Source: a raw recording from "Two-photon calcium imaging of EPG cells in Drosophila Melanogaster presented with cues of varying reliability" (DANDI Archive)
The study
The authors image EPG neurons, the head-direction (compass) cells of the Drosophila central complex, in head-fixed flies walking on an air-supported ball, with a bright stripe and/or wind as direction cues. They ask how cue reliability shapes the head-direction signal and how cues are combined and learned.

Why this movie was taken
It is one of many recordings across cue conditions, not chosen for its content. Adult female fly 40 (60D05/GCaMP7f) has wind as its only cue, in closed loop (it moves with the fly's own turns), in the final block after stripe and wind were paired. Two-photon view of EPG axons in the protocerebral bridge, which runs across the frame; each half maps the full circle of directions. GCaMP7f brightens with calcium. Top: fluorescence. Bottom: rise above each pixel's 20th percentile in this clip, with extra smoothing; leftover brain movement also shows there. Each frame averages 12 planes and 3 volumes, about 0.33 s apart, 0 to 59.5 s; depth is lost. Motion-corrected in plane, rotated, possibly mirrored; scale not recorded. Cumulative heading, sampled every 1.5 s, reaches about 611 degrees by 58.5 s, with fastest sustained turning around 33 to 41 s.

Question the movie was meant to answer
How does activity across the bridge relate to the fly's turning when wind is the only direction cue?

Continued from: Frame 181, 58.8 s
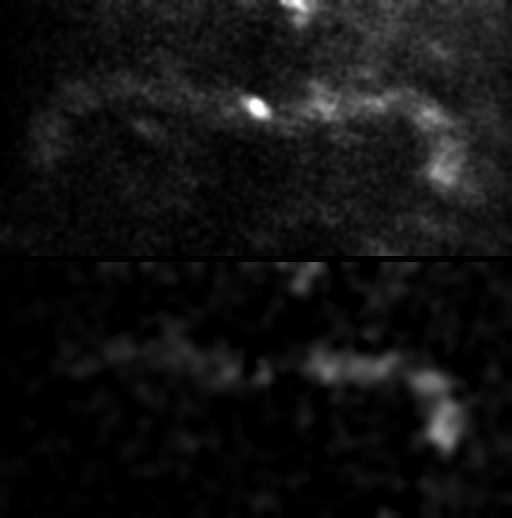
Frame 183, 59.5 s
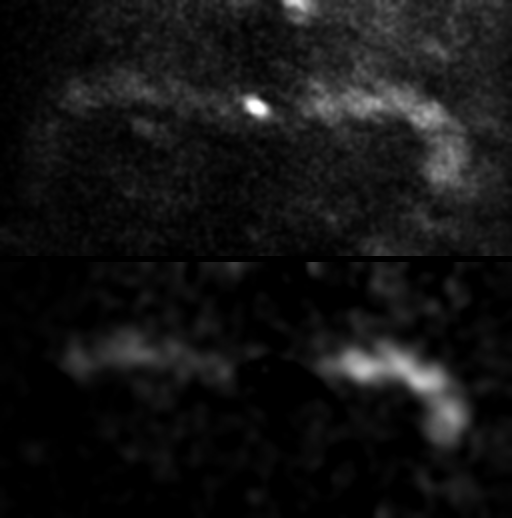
The compass bump is leaving the position it held and rotating in the same matched direction as at 34.7 to 35.0 s. In the stronger half, EPG axons in the far outer limb first brighten at 59.2 s, then lose GCaMP7f signal by 59.5 s as the bend and mid-bridge rise sharply. In the weaker half, activity beside the midline fades while the glomeruli toward the bend strengthen and the outer limb goes quiet. So the spread at 58.8 s, whose direction I left open, now looks like the start of this move, with weak activity running ahead of the main peak.

PEN input has probably begun to excite EPG neurons ahead of the bump, with calcium lag and incomplete inhibition keeping it broad. The heading trace stops at 58.5 s, so no turn can be matched to this moment. The fly had already turned about 120 degrees since 49.5 s without the bump following, and a shift of about 50 degrees in this direction reduces that lag. The movie ends mid-shift.

With wind alone, the bump follows the direction of the fly's turning and nearly its total, but in pauses and jumps rather than smoothly.

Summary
EPG neurons encode heading as one calcium bump, copied in each half of the bridge. In other work, recurrent excitation and broad inhibition maintain it, PEN neurons shift it with turns, and ring neurons anchor it to cues. Here the copies move together as one map. From 0 to 13.5 s the bump shifts about two glomeruli and rocks back and forth. From 14 to 33 s it straddles the end of its map, lighting the outer limbs of both halves and the glomeruli beside the midline. From 33.7 to 36 s it sweeps round the bend to mid-bridge, slows by 39.6 s near its 0.0 s position, and crosses the map's end again by 42 s. It then stays around the end, with a fading remnant at mid-bridge until about 50 s, and moves off at 58.8 to 59.5 s.

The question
The bump rotates in the same sense as the fly and by nearly the same total: about 525 degrees by 58.5 s and 600 by the last frame, against 611 turned. Position and heading agree better than when the heading trace is shifted in time. In another recording of this fly with wind alone, a fast reverse turn moved the bump the opposite way by a similar angle.

The match is uneven. From 33 to 42 s the bump moves about as far as the fly turns, roughly 1.2 degrees per degree, though it lags and then catches up. From 13.5 to 33 s and from 42 to 58.5 s it moves only 0.1 to 0.2 degrees per degree, including about 100 degrees of turning it ignores after 49.5 s. Bump strength does not follow turning speed over the whole minute, although it is high during the fast turn. The wind's contribution cannot be separated from self-motion, since both change with each turn.

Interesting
1. The bump pauses around the end of its map, then jumps ahead as if catching up (33.7 to 35 s, 40.5 to 42 s, 58.8 to 59.5 s). The network may have a sticky sector there, or dim glomeruli near the midline may compress the measured position. The pauses are fairly certain, their cause is not. Imaging the ellipsoid body ring, which has no ends, would separate these.

2. What look like collapses and regrowth before 13 s are mostly shifts: as the inner sites dim, the outer limb of the weaker half takes over. Backward swings coincide with small reverse turns at 7.5 and 10.5 s. I am fairly confident of the shifts, less of the link to turning, which rests on a few heading samples. Faster heading data would test it.

3. Weak, broad activity precedes movement at 34.0 to 34.3 and 58.8 s, partly ahead of the later peak. Inhibition might loosen before rotation, making shifts easier. Confidence is low: there are two events, and calcium lag, frame averaging or brain movement may contribute. Faster imaging with a voltage indicator and precise turn onsets would test it.

